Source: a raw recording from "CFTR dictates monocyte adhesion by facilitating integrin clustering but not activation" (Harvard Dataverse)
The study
The authors ask how the chloride channel CFTR, mutated in cystic fibrosis, bears on monocyte adhesion and on integrins, the adhesion receptors. This collection holds flow-chamber recordings from three experiment days, with or without the chemokine CCL2 and with 0, 10 or 50 µM CFTR inhibitor.

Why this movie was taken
It is one field of the CCL2 plus 50 µM inhibitor condition, for comparison with the others. The paper describes a chamber coated with P-selectin and ICAM-1. 'Rolling' in the file name is the assay, not a description of each cell. Images are greyscale transmitted light with DIC-like relief; nothing is fluorescent, so integrins cannot be seen. Dark bands at top and bottom appear to be the channel walls. Flow is right to left (inferred from motion). 512 x 512 px, about 0.97 µm per pixel (inferred); 200 frames, 0.3 s apart, 0 to 59.7 s, every third raw frame. No registration or shading correction. Not recorded: cell source (other folders use human blood monocytes), inhibitor compound and timing, shear stress, and time since flow began. No addition during the movie is recorded. Cell density differs between fields.

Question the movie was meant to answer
How do monocytes move or stay in place on the coated surface under flow with CCL2 and 50 µM CFTR inhibitor?

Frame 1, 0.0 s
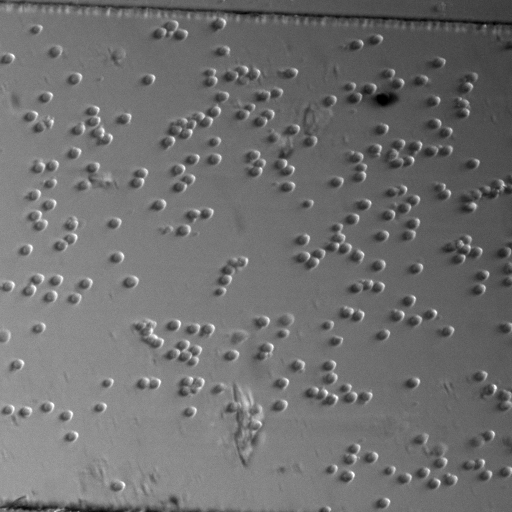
These cells, presumably monocytes, are held at an artificial vessel wall, where two adhesion systems can act against the drag of flow. P-selectin normally binds PSGL-1 on leukocyte microvilli through bonds that form and break quickly, so a captured cell rolls. CCL2, acting through CCR2, can then signal inside the cell to switch integrins such as LFA-1 and Mac-1 to a high-affinity state and gather them into clusters, and their binding to ICAM-1 stops the cell. The study asks whether CFTR influences that step. In other work, cystic fibrosis monocytes adhere poorly because their integrins cluster badly even when activation is normal (PMC13685610). Here the channel is inhibited at 50 µM, and the balance between moving and stationary cells is the readout, since the integrins themselves cannot be seen.

The surface is already well populated: roughly 250 cells, most about 12 µm across and in the same focal plane, so capture began before this recording. Most are round and compact, as expected for cells that are rolling or only recently arrested. A handful of broader, low-relief discs, mostly below mid-channel, could be cells that have already flattened, or out-of-focus material. Many cells sit in pairs, short strings and clumps, perhaps because bound cells catch others or disturb the local flow, though clumps could also have arrived intact. One frame cannot separate rolling from arrest, and the inhibitor's effect can be judged only against the other conditions.

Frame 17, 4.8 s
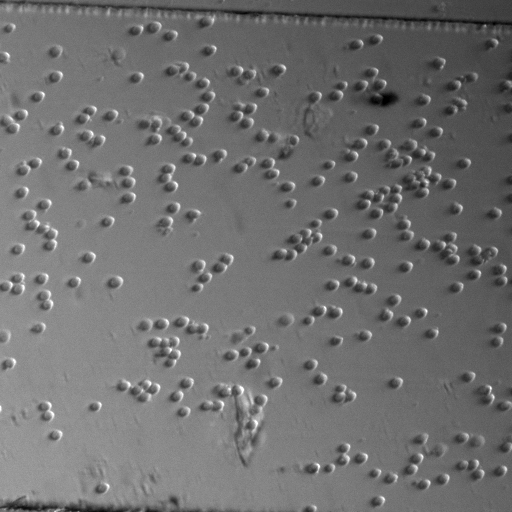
Most of the monocytes are rolling: they creep downstream while staying in focus at the wall, and they stay round. Typical cells move at about 2 µm/s, most within 1 to 6 µm/s, slow enough that the surface must be braking them. The likely basis is P-selectin–PSGL-1 bonds breaking at each cell's rear while new ones form in front. The spread in speeds probably reflects differing bond numbers. A minority, including a pair near the upper wall, hold position, as integrin–ICAM-1 binding could produce, though five seconds cannot establish firm arrest.

Clusters here have two origins. Some are loose: the five-cell string at mid-channel shifts about 20 µm while its members change places, so unequal rolling speeds and brief collisions explain it. Others hold together: below mid-channel, a clump sheds one slow roller, then about four of its cells streak away as a unit after 1.2 s and are gone by 2.4 s. Their departure uncovers one cell that does not move at all, so within a single clump wall grip differs greatly between neighbours. CCL2 has not stopped most cells here, but whether CFTR inhibition is responsible requires the comparison conditions.

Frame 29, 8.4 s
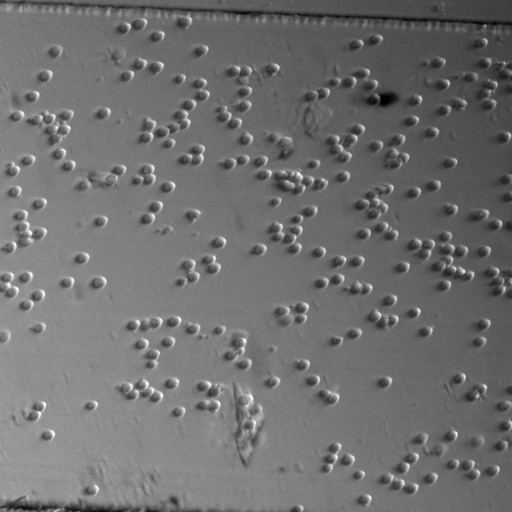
A clump of monocytes sweeps past slower rolling neighbours, showing that some of them travel as a unit. Near mid-channel it covers roughly 24 µm in 0.6 s, slows as it meets a group rolling at the wall, then pulls away after about 7.2 s at about 40 to 60 µm/s. It leaves a smaller group behind, and its shifting outline suggests that it tumbles. Neighbouring single cells keep to about 2 to 4 µm/s. Cell-to-cell adhesion probably holds the clump together, perhaps through PSGL-1 and bridging platelets. Its taller profile would reach faster fluid while only some cells touch the surface, so drag could outpull their P-selectin bonds. The collision may have slowed it by contact or by adding attachments.

This larger group therefore behaves like the small clump that streaked away earlier: a cohesive travelling aggregate rather than a chance meeting of rollers. The pair near the upper wall and a few single cells still hold position, strengthening the case for arrest, while most others keep rolling.

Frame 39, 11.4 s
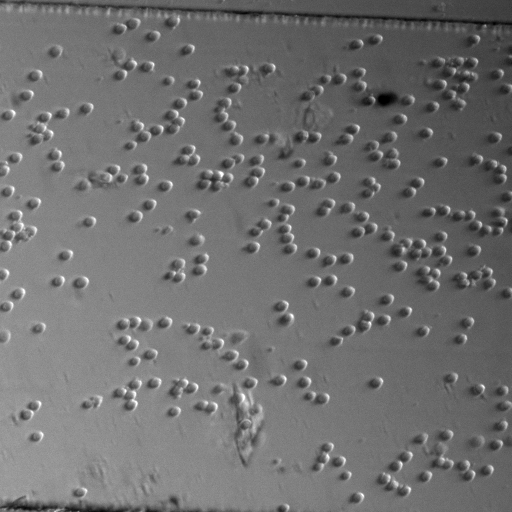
The monocyte clumps alternate between fast transport and slow rolling, which fits a changing number of cells touching the wall. At mid-channel, about seven cells part from three slow neighbours and travel roughly 75 µm in 3 s, unevenly: near 15–20 µm/s at first, fastest around 10.5 s while tightly piled, then only about 10 µm/s once they lie side by side in one focal plane. Rolling flat probably lets more cells engage P-selectin and lowers the clump's profile in the flow. This supports the earlier tumbling interpretation.

Upstream near the upper wall, a fast group, smeared by motion at 9.9 s, slows among rolling cells by 10.5 s and stays with them. Contact with those neighbours may help capture it, but slowing is not arrest.

Most single cells still roll at about 2–6 µm/s. The upper-wall pair and a few scattered cells remain in place, now for over 11 s in the pair's case, with no evident wave of new arrests.

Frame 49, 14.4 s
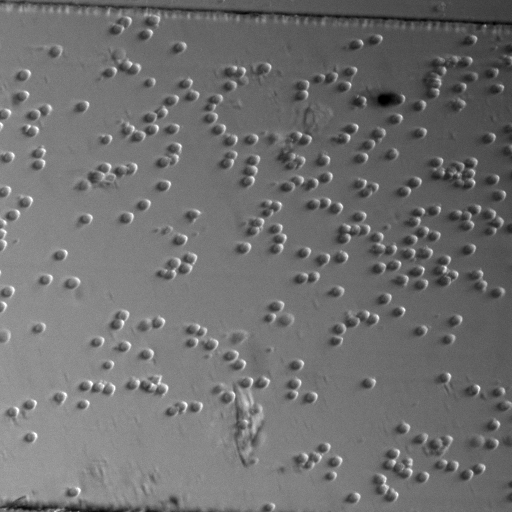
Brief, uneven braking still governs the monocyte aggregates, while the single cells keep rolling steadily. Near the upstream edge, a group of two or three cells overtakes a slow roller and covers about 100 µm between 12.0 and 12.9 s, over 100 µm/s. It slows sharply by 13.8 s among cells beside a deposit near mid-channel and has barely moved by 14.4 s. So fast run is probably transport with few or no wall bonds; collision may bring cells into P-selectin contact, but the deposit could also obstruct them.

A cluster of about ten cells appears upstream by 12.9 s, apparently mixing with a chain already rolling there. It piles up, then flattens again while averaging roughly 15 µm/s, further support for tumbling. The earlier seven-cell clump, tightly piled at 12.3 s, has left its place by 12.9 s, so its flat rolling was only temporary.

Singles mostly creep at 1–4 µm/s. The upper-wall pair remains fixed, with no general shift toward arrest.

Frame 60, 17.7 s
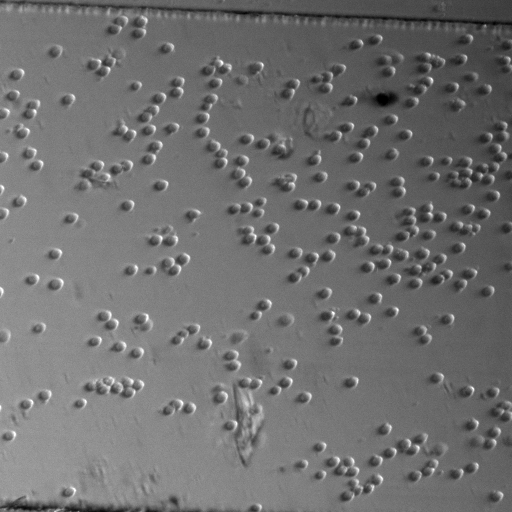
Monocytes are still exchanging partners by brief release and recapture, rather than settling into firm adhesion. Near mid-channel on the downstream half, two cells leave the front of a small cluster: the leader pulls roughly 30 µm ahead, most of it in the first two seconds before it slows, while the three left behind roll at about 2–4 µm/s. Such a spurt followed by slow rolling fits the loss of several P-selectin bonds, then rebinding. Closer to the lower wall, a trailing group instead catches slower rollers and packs into a cluster of about seven.

The clump that braked beside the deposit holds only until 14.7 s and is gone 0.3 s later, so that stop lasted little more than a second and was not arrest. Just below, two slow rollers run up against a cell that has not moved and heap onto it by 17.4 s. The cell beneath holds its place, so it is far better anchored than its neighbours.

Most singles roll at 2–5 µm/s. The upper-wall pair and several isolated cells still do not move, now for nearly 18 s in the pair's case, consistent with integrin-mediated arrest. One isolated roller near the lower wall has slowed from about 3 to about 1 µm/s with no neighbour to brake it, but the moving majority shows no such change.

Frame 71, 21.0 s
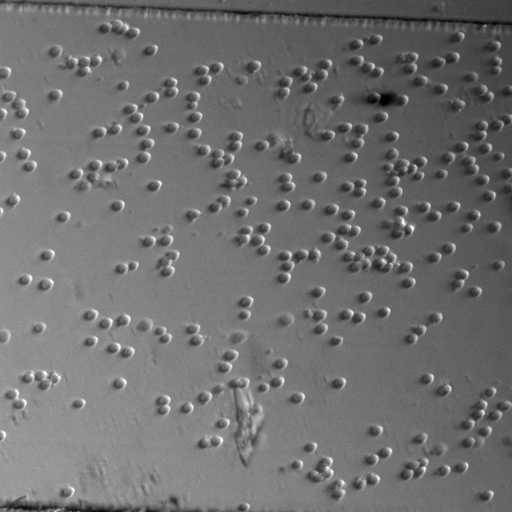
Monocyte clumps still move in a slow–fast–slow cycle, and one full cycle is now visible. Upstream, at mid-channel, a tight cluster joined to a chain of rolling cells creeps at about 4 µm/s until 19.2 s, then breaks away, jumps roughly 50 µm in 1.2 s and brakes sharply by 21.0 s among slower neighbours, one of them a cell that has not moved. The clump probably loses its few wall bonds nearly together as drag tips it forward, then regains P-selectin contact, helped by the cells it hits. A downstream cluster near the lower wall also piles up around 19.2 s and averages about 20 µm/s, leaving a slower cell behind. So piling often accompanies release, though not always a fast one: a cell heaped on the fixed neighbour below the deposit slips past it by 18.3 s and simply goes on rolling slowly.

Closer to mid-channel, trailing cells catch a loose group and compact it to roughly fifteen: unequal rolling speeds build new clusters.

Singles mostly roll at 2–5 µm/s. The upper-wall pair and scattered singles remain fixed at 21 s. The decelerating roller near the lower wall now creeps at only about 0.4 µm/s, but there is no general shift toward arrest.

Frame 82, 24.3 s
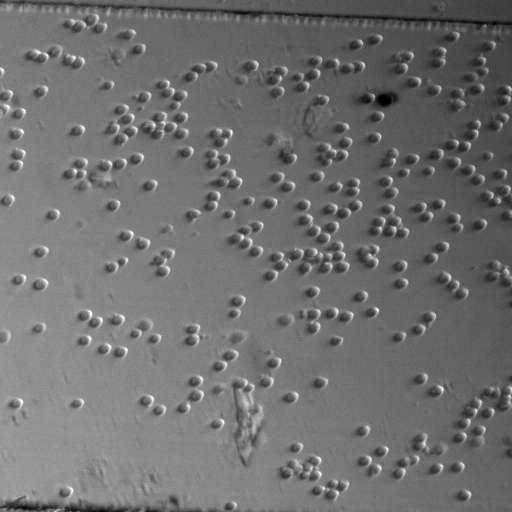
The monocyte aggregates are now splitting as well as growing, so the wall bonds of some members can outlast their links to neighbours. The fifteen-cell group upstream of mid-channel separates by about 22 s: its front cells pile up, pull ahead and flatten into a chain of slow rollers, while four or five follow as a separate cluster. Just above it, a piled clump flattens into about seven cells and then creeps at roughly 3 µm/s, again consistent with more cells gaining P-selectin contact. Far downstream, a four-cell cluster stays nearly in place, piles up by 23.1 s and is gone by 24.3 s, another release preceded by piling.

A compact group arrives beside the ring-shaped deposit by 22.8 s and most of it has left at 24.3 s, when another appears downstream among slow rollers. They may be the same cells after a run of some 150 µm in 0.3 s, but I cannot trace them through the gap.

Singles still roll at about 1–5 µm/s, and the upper-wall pair and scattered cells remain fixed. One roller has now joined them: the lone cell near the lower wall, slowing over some 20 s and 50 µm, comes to rest by about 24 s. Its gradual halt with no neighbour fits a rising number of integrin bonds, although slower flow beside the wall could help. No wider shift toward arrest is visible.

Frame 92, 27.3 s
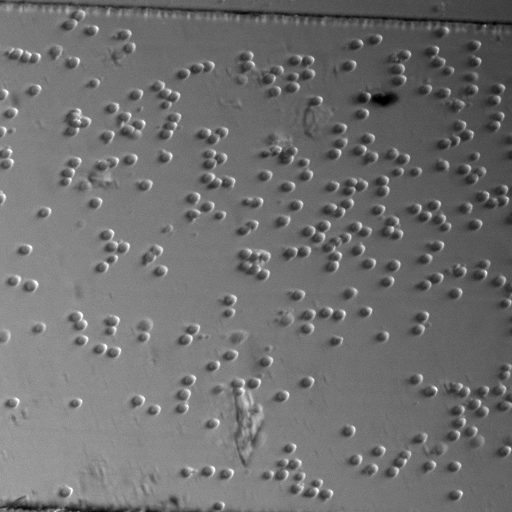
Several monocyte groups release and are recaptured within seconds, and stationary or slow cells seem to act as brakes. Below the ring-shaped deposit, about four cells let go after 24.3 s, cover roughly 40 µm and stop by 25.2 s against a cell that has not moved. They pile around it, then begin to flatten. An anchored cell probably offers a partner to hold or bump against while newcomers rebuild P-selectin bonds, though debris there may contribute.

In the long chain at mid-channel, the rear cells heap up, overtake two slow rollers at about 25.8 s and land roughly 65 µm on among slower ones, making a compact group of about nine. Those overtaken were presumably better bonded to the wall. Near the lower wall, three cells leave a cluster and travel fast until 26.4 s, then slow in a flat row, again linking flattening with braking.

Singles still mostly roll at 1–5 µm/s. The upper-wall pair stays fixed at 27 s, but captured groups show no sustained arrest yet.

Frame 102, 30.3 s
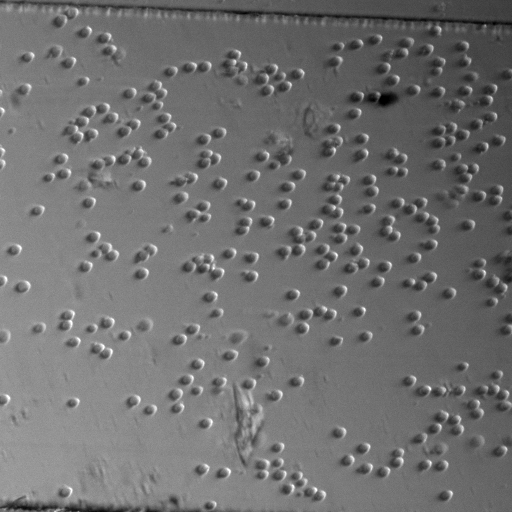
Aggregation and braking remain reversible: the nine-cell monocyte group just captured at mid-channel lets go again. It piles up and jumps over 20 µm by 27.9 s, dropping about three cells that continue at slow-rolling speed. The remaining core averages roughly 12 µm/s and flattens again by 30.3 s. Tipping probably concentrates drag on a few basal P-selectin bonds, while the dropped cells held the wall better than their partners.

Under the ring-shaped deposit, the four-cell group breaks up too. Two members edge forward, then leave between 28.2 and 28.8 s at about 100 µm/s, while others remain with the anchored cell. That stop was therefore a temporary catch for at least part of the group, not integrin-mediated arrest.

Near the upper wall, a piled pair surges at roughly 50 µm/s after 28.8 s, then brakes on reaching two slow rollers, again suggesting that contact aids recapture. Singles keep to about 1–5 µm/s. The fixed upper-wall pair has now held for 30 s, and the roller that came to rest near the lower wall has not moved again, but recruitment to arrest has not spread beyond such isolated cells.

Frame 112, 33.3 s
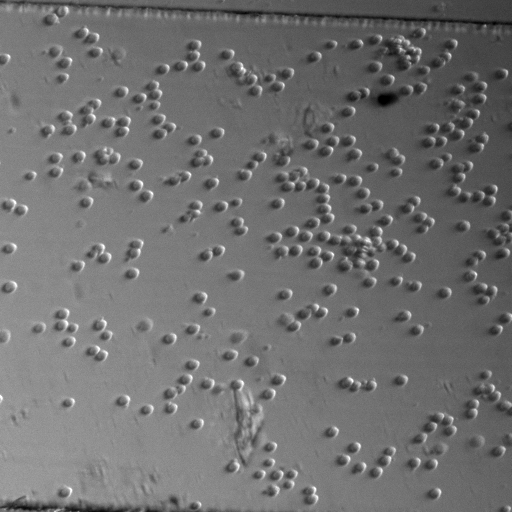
The largest monocyte aggregate so far, probably more than a dozen cells piled together, is driven through slow rollers that fail to stop it. Entering mid-channel from upstream, it covers about 110 µm between 30.9 and 33.3 s, unevenly at roughly 20–60 µm/s, and is still fast as it enters a dense patch of rollers. Drag on this tall cluster probably exceeds what the few P-selectin bonds at its base can resist. Contact with the scattered rollers met so far has not been enough to hold it. Three cells lie in its wake, either shed or overtaken.

The recently flattened nine-cell core has mostly left its place by 30.9 s, leaving slow cells behind, so flattening again gave only temporary capture. Near the upper wall, another piled group arrives by 33.3 s just upstream of the fixed pair; whether it will brake there is not yet clear.

Singles still roll at about 1–5 µm/s. The fixed pair has held for 33 s, with no visible shift toward arrest.

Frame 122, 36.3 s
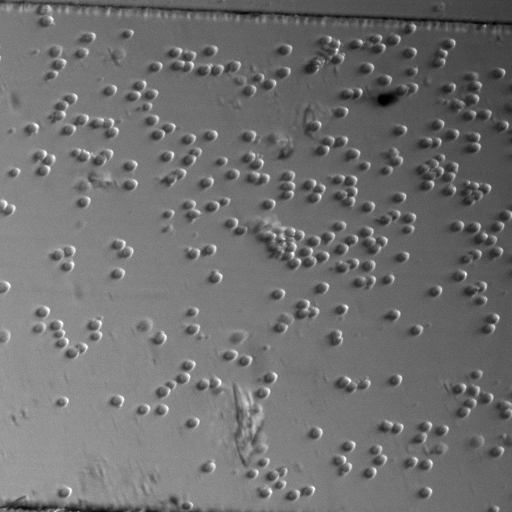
Dense rollers do brake the large monocyte aggregate, though only partly. It ploughs through them at about 20 µm/s until 35.4 s, then speeds up to roughly 35–50 µm/s, with its leading cells blurred at 36.3 s, probably as they tip up into faster fluid. Repeated collisions, and perhaps new P-selectin bonds, slow the clump without capturing it.

The piled group near the upper wall tests the fixed pair directly. It slows to about 15 µm/s alongside the pair, slips past after 35.4 s with a jump of roughly 20 µm, then slows again as it strings out, apparently leaving a few cells behind. The pair neither stops the group nor is dislodged, consistent with strong, probably integrin-mediated anchorage, although any contact may have been slight.

Upstream, a compact clump arrives by 35.4 s and drops to about 10 µm/s among slow rollers. Singles roll at about 1–7 µm/s. The fixed pair has held for 36 s and the cell that came to rest near the lower wall stays put, with no general shift toward arrest.

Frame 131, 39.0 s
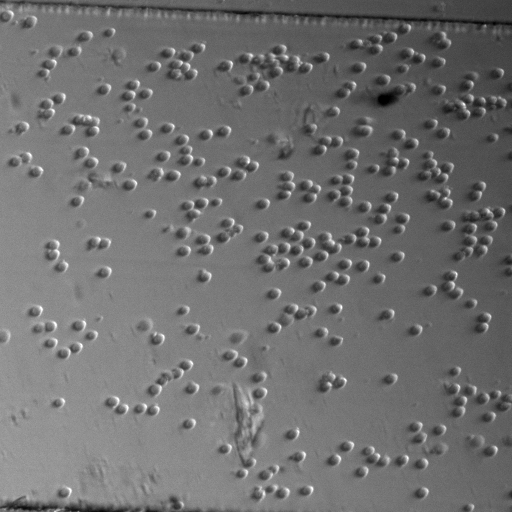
The largest monocyte aggregate finally loses the wall. After its leading cells tip forward it slows again to about 15–20 µm/s and spreads between 37.2 and 38.1 s, revealing around twenty cells. It is smeared by motion at 38.4 s and already gone at 38.7 s. If it stayed in the focal plane it must have exceeded roughly 600 µm/s, hundreds of times rolling speed; it may instead have lifted into the stream. Such abrupt loss suggests that its remaining P-selectin bonds failed nearly together: once some break, the others carry more load. A few cells in its former place now move as slow rollers, probably left behind because they held the wall better than their partners.

The group that passed the fixed pair shows the opposite outcome. It hardly advances until 37.2 s, surges about 20 µm around 37.8–38.1 s, then slows and flattens into a chain among slow rollers, again consistent with recapture.

Most singles still roll at 1–5 µm/s. The fixed pair has held for 39 s, with no visible shift toward arrest.

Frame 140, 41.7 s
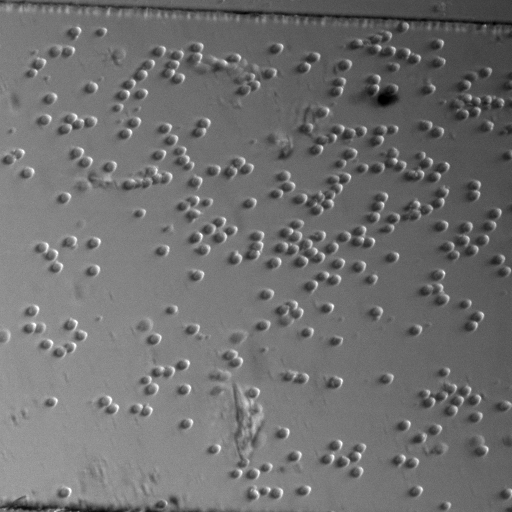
Recapture of the monocyte group that passed the fixed pair proves temporary. Its flattened chain piles up again from about 39.9 s while averaging roughly 10 µm/s. Between 41.4 and 41.7 s its front cells streak away at probably more than 100 µm/s, leaving several slower cells, again as if the basal P-selectin bonds of the pile failed nearly together.

Elsewhere groups are braking. A blurred clump arriving beside the ring-shaped deposit at 39.0 s slows among rollers and unpacks into a row. Farther downstream, about four cells appear at 40.8 s, cover roughly 40 µm, and by 41.4 s line up behind a cell that has not moved, another case of a bound cell acting as a brake. Nearer the lower wall, however, two cells leave a small clump, gain about 30 µm and then slow with no visible neighbour, so new wall bonds may suffice.

Most singles roll at 1–5 µm/s. The fixed pair has held for over 41 s, with no visible shift toward arrest.

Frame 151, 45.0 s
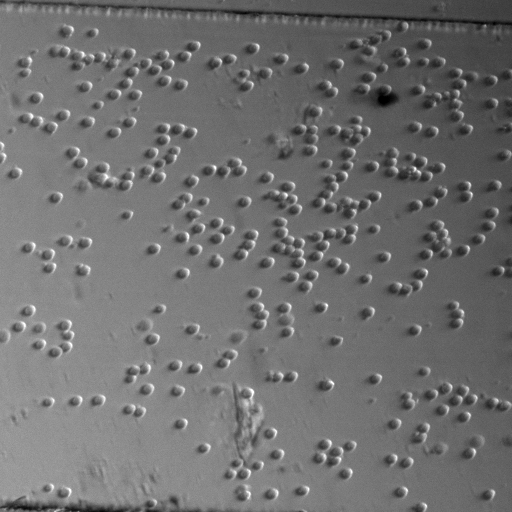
The monocytes that streaked away near the upper wall did not leave the surface: they lose most of their wall grip, then regain it. They cover roughly 90 µm in about 1.2 s, brake by 42.9 s beside the star-shaped deposit and then unpack into a row creeping past it. Rebound P-selectin bonds could explain this, but the deposit may also have obstructed them.

At mid-channel, a piled clump creeps at about 6 µm/s until 43.2 s, jumps roughly 40 µm by 44.4 s, leaving slower cells behind, and slows among rollers. A neighbouring cluster downstream surges about 25 µm over the same 1.2 s. By contrast, the pile just above hardly advances, so heaping alone does not guarantee release; the number of basal bonds probably decides. Farther upstream, a loose group draws together into about eight cells as rear members catch the front.

Most singles still roll at 1–5 µm/s, and the fixed pair holds at 45 s. Near the upper wall, a single roller that entered at about 5 µm/s has slowed over some 10 s to about 0.1 µm/s, a second gradual halt. Downstream, a cell that had barely crept since about 10 s is rolling again at about 0.7 µm/s. Individual cells therefore change state in both directions, without a net shift toward arrest.

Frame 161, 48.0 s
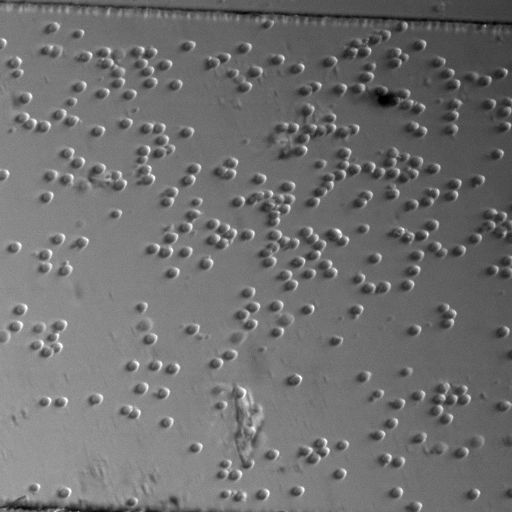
The monocyte pile that jumped and then slowed at mid-channel in the last interval lets go a second time, so its recapture was only a delay. It creeps at about 10–15 µm/s until 45.9 s, blurs at 46.5 s, jumps roughly 30 µm by 47.1 s, pauses, then moves another 20 µm or so into a slower cluster. The chain it slips past keeps its slow roll. Those chain cells probably hold enough P-selectin bonds, while the pile sheds and regains its few basal ones. The pile just above, which hardly advanced before, behaves differently: it unpacks in place into a row by 45.3 s, and its members only roll slowly, so staying bound at the base let it settle.

The row beside the star-shaped deposit is released: its front members heap up at 45.6 s and have left the field by about 47.1 s, while others roll on. Elsewhere capture dominates: a pile near the ring-shaped deposit unpacks into a row, and one joins a neighbouring chain.

Most singles still roll at about 1–5 µm/s. The fixed pair and a few isolated cells hold at 48 s, with no general shift toward arrest.

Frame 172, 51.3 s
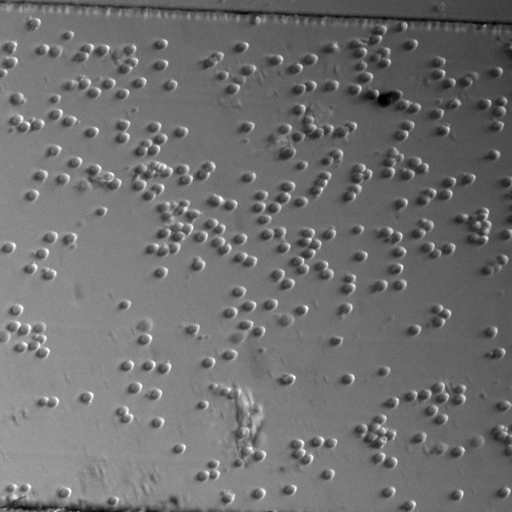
The contrast between transient tethering and firm attachment is clearest at mid-channel, where a monocyte pile sweeps past a cell that has not moved. The pile advances at roughly 15–20 µm/s until 50.1 s, then at about 50 µm/s. It leaves two slow cells behind, overruns the stationary cell and is among rollers just downstream by 51.3 s. That cell is not dislodged, consistent with strong, probably integrin-mediated attachment, though it did not halt the pile.

Near the lower wall a fixed cell does act as a brake: a streaking clump stops sharply on top of one by 49.8 s, creeps over it, then surges again after 50.4 s into two rollers, leaving the fixed cell in place. Its regained P-selectin bonds were probably few. Anchored cells are therefore unreliable brakes. Above mid-channel, a tight three-cell group, perhaps joined by faster arrivals, tips up after 49.2 s, slips past a rolling pair and piles up among slower cells.

Most singles still roll at 1–6 µm/s. Several scattered cells stay fixed, most of them still round. One below mid-channel, fixed since the first seconds, has lost about a third of its relief and looks broader, as a cell flattening onto the surface would. There is no general shift toward arrest.

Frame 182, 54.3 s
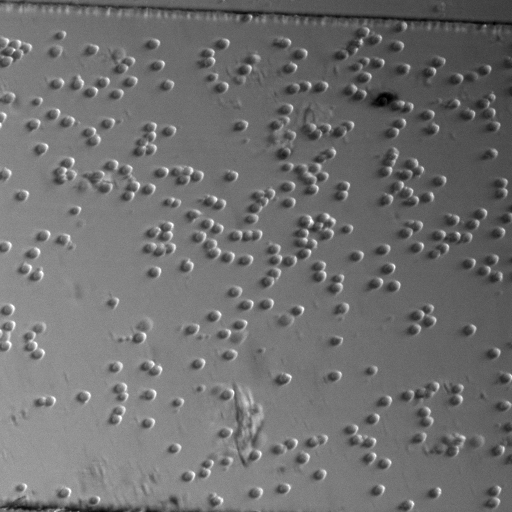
Flattening again works as a temporary brake. An upstream monocyte pile of about eight advances roughly 15 µm, then unpacks by 52.2 s into a row and a trailing pair that only creep, as expected if more cells reach P-selectin. Just downstream, about four cells show how short-lived this can be: they travel at roughly 40 µm/s, pause as a flat chain at 53.4–53.7 s, then jump about 50 µm in 0.6 s and pile into slow rollers, making a cluster of about ten. The new bonds were probably too few to resist drag.

Below the ring-shaped deposit, the upper cells of another pile run into a chain ahead after 52.8 s, while the two beneath keep rolling at about 3 µm/s. Wall grip therefore outlasts cell–cell contact for those two.

Most singles roll at about 1–8 µm/s. Several scattered cells hold position, most of them round; the flattened one below mid-channel keeps its broad, low outline. No wave of arrest appears by 54.3 s.

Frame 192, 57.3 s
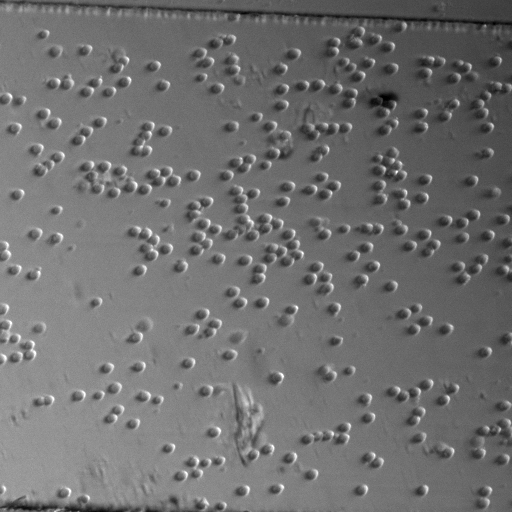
Partial capture by slow neighbours continues to control the monocyte groups. At mid-channel, about four cells break from a larger cluster, cover roughly 70 µm in 1.5 s and brake by 55.8 s behind a slowly rolling single cell, where they lie flat. The leader then streaks away at 56.7 s, but the other three barely advance through 57.3 s. That fits rebuilt P-selectin bonds, helped by the neighbour, with fewest in the lead cell. Farther upstream, a few cells break from another cluster after 55.8 s, cover about 70 µm and lie in a short row behind a second single roller by 56.4 s. The ten-cell cluster splits: its piled upper cells jump about 30 µm by 54.9 s into a row ahead, while the rear members roll on at about 3–4 µm/s. Upstream, a pile merges with a slow column to make a tight group of about eight.

A loose foursome below mid-channel shows differing wall grip directly: one member stays fixed while three roll ahead at about 1–5 µm/s. This cell itself rolled some 30 µm early in the recording and slowed to a halt gradually, so it is probably held by its own integrin bonds, not by its neighbours.

Most singles still roll at about 1–6 µm/s. Several scattered cells remain fixed, most of them round, with no general shift toward arrest by 57.3 s; whether CFTR inhibition explains this still needs the other conditions.

